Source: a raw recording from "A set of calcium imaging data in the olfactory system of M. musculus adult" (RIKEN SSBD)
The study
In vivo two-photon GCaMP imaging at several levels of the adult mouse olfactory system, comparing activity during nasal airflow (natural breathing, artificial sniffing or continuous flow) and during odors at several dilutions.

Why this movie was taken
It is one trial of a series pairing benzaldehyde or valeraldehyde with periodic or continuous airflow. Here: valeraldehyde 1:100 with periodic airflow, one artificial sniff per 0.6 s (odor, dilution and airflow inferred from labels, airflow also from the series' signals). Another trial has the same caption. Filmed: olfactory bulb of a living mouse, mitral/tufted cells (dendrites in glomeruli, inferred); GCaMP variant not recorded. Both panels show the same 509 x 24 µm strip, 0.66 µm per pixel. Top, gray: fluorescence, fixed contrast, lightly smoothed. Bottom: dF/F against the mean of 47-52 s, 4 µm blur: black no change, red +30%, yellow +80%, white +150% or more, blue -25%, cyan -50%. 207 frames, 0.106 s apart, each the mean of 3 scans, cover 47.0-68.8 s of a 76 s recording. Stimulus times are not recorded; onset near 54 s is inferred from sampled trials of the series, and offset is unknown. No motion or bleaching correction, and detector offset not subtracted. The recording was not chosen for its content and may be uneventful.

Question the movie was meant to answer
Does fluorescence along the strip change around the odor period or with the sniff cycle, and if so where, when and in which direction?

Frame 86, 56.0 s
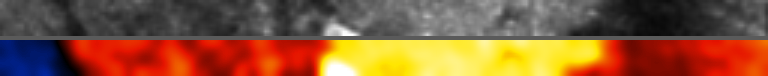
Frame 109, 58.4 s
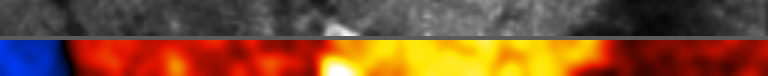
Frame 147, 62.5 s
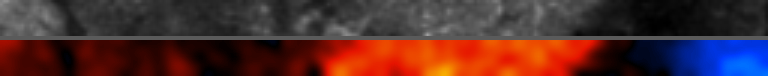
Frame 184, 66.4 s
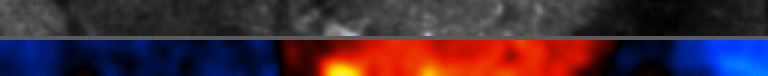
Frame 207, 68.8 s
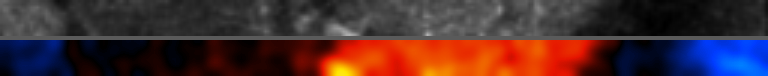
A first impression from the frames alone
Sniff-locked pulses regrow to many times their pre-odor size after calcium has already returned to baseline. Seen: the responders reach their pre-odor mean near 61.3-61.4 s. Pulses then reappear at 62.4 s, grow over three to four cycles to roughly 80-90% (notes) and persist to the end, against roughly 10% before odor. The kymograph at the border shows the same quiet interval and regrowth. Established: GCaMP decay alone would only decline. Inference: simple residual odor washing out should also decline, so growth followed by a plateau suggests either recovery from adaptation or inhibition against persisting low odor, or sensitised airflow-driven release. Late odor desorbing from mucus or tubing with each sniff remains a strong rival. The notes report the same in a repeat trial, and a smooth late rise with continuous airflow.

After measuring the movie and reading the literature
Sniff pulses return enlarged after strong odor ends
In both trials with valeraldehyde and sniffing, one patch of mouse smell-relay neurons returned to baseline for about a second after the odor response ended and then pulsed with every sniff about three times more strongly than before the odor, but whether a trace of odor remained was not measured.

The cause is untested: no odor trace, blank switch, sensory-axon imaging or dilution series was available. The observation itself is real in 2 of 2 valeraldehyde trials with artificial sniffs, in one patch of one field.

Before odor, each sniff produced a pulse of 0.22 dF/F in this patch. After the last odor peak at 60.55 s one pulse was missing and the next was small, with fluorescence at or just below its pre-odor level. Pulses then grew over three cycles to 0.79 and averaged 0.72 to the end, a 3.3-fold increase and less than the first reader implied. The second trial went from 0.20 to 0.70. All 22 sub-blocks of the patch grew in both trials, and unnormalised signals show the same.

With continuous airflow, the one valeraldehyde trial dips and then rises to about +46% (gray) without pulses, so the late state follows the airflow mode. Neither of 2 benzaldehyde sniff trials shows the dip or enlarged pulses, though benzaldehyde drives the patch less and is an unmatched control.

The processing is unlikely to have made it. Averaging three scans leaves over five frames per sniff; a fixed baseline and blur cannot create a 3-fold regrowth confined to one patch; a neighboring air-driven region pulses unchanged; net displacement is at most 0.6 pixel. The excerpt omits the last 7 s, so the eventual decline is unseen.

The right-edge region was also strongly excited by valeraldehyde, yet afterward falls 46% below baseline with smaller pulses. Strong prior activity alone therefore does not enlarge sniff pulses.

My best guess (40%) is residual valeraldehyde acting on a sensitive glomerulus whose response is briefly hidden by adaptation or inhibition. Measurements against it: late activity declines only 8-14% over the last 5 s, and late pulses lie nearer clean-air than odor timing. Their 20 ms delay from air pulses also occurs after benzaldehyde, so it is not evidence for weak odor. A selective air-driven after-state (30%) and a dip and return in delivered odor (25%) remain open.

The record describes no post-odor effect, and the source paper was not found. The nearest paper opened, PMC13066794, reports long, mostly inverted OFF states in mouse glomeruli; PMC3578271 reports offset and rebound responses. A 2013 afterimage paper, seen only as a citation, may be closer. What remains unmatched in what I read is sniff-locked re-excitation of an ON responder after a short gap, beside a suppressed co-responder.

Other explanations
1. Selective gain increase of airflow-driven input, or an after-state in the bulb, without odor. About 30%. For: pulses follow airflow and lie near air timing; inverted OFF states are published. Against a general form: 2 strongly excited regions lose rather than gain pulses (right edge after valeraldehyde, left-middle after benzaldehyde). Against a selective form: nothing decisive.

2. Delivered odor itself dips and returns (valve flush then leak, or late desorption). About 25%. For: simple, and dip and return occur in 3 of 3 valeraldehyde trials. Against: nothing decisive; the left-middle region shows no second rise but may be insensitive.

3. Motion, focus, bleaching, display or averaging. About 3%. Left pulses are unchanged, shifts are small, 22 of 22 blocks agree, unnormalised signals agree.

4. A deliberate second weaker stimulus. About 2%. Not in the record, but no protocol is available.

5. GCaMP decay alone. Under 1%; amplitude grows after baseline is reached.

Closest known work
Nearest opened: PMC13066794 (passages), two-photon imaging of mitral/tufted dendrites in mouse glomeruli. Same: glomerular activity long after odor, including suppression after offset, with odor timing checked by photoionization. Differs: awake mice; emphasizes OFF activity anticorrelated with the ON response. The right edge fits it; the main patch, an ON responder that re-activates, is less expected. What is left as new: sniff-locked re-excitation after a gap of about two sniffs, beside a suppressed co-responder, and tonic under continuous flow. I did not read the whole paper.

PMC3578271 (opened, passages): OFF and rebound firing in juxtaglomerular neurons. Same: offset-linked activity. Differs: OFF responses are transient, rebound follows inhibition, other cell types.

Patterson, Lagier and Carleton 2013 PNAS, on a persisting odor afterimage in the bulb: not opened, not found by search, seen only as a citation. May be closer.

PMC5719977 (not opened; abstract): mitral cells adapt to continuous odor; relevant to adaptation, not regrowth.

PMC4585128 (not opened; abstract): glomerular habituation reflecting reduced peripheral input.

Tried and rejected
Slow indicator decay: rejected by regrowth. Motion or gain change: rejected by the stable left region and small shifts. Baseline normalisation: rejected by unnormalised pulses. A local bright spot: rejected, 22 of 22 blocks grow. General sensitisation of all strongly excited regions: contradicted by 2 regions. A response to any odor ending: contradicted by 2 benzaldehyde trials, with the caveat of weaker drive. Change of sniff rate: rejected, 0.60 s throughout. Late-pulse phase as evidence for weak odor: withdrawn from my first draft, because benzaldehyde trials show the same small delay. 'About two silent sniffs': narrowed to one missing and one small pulse.

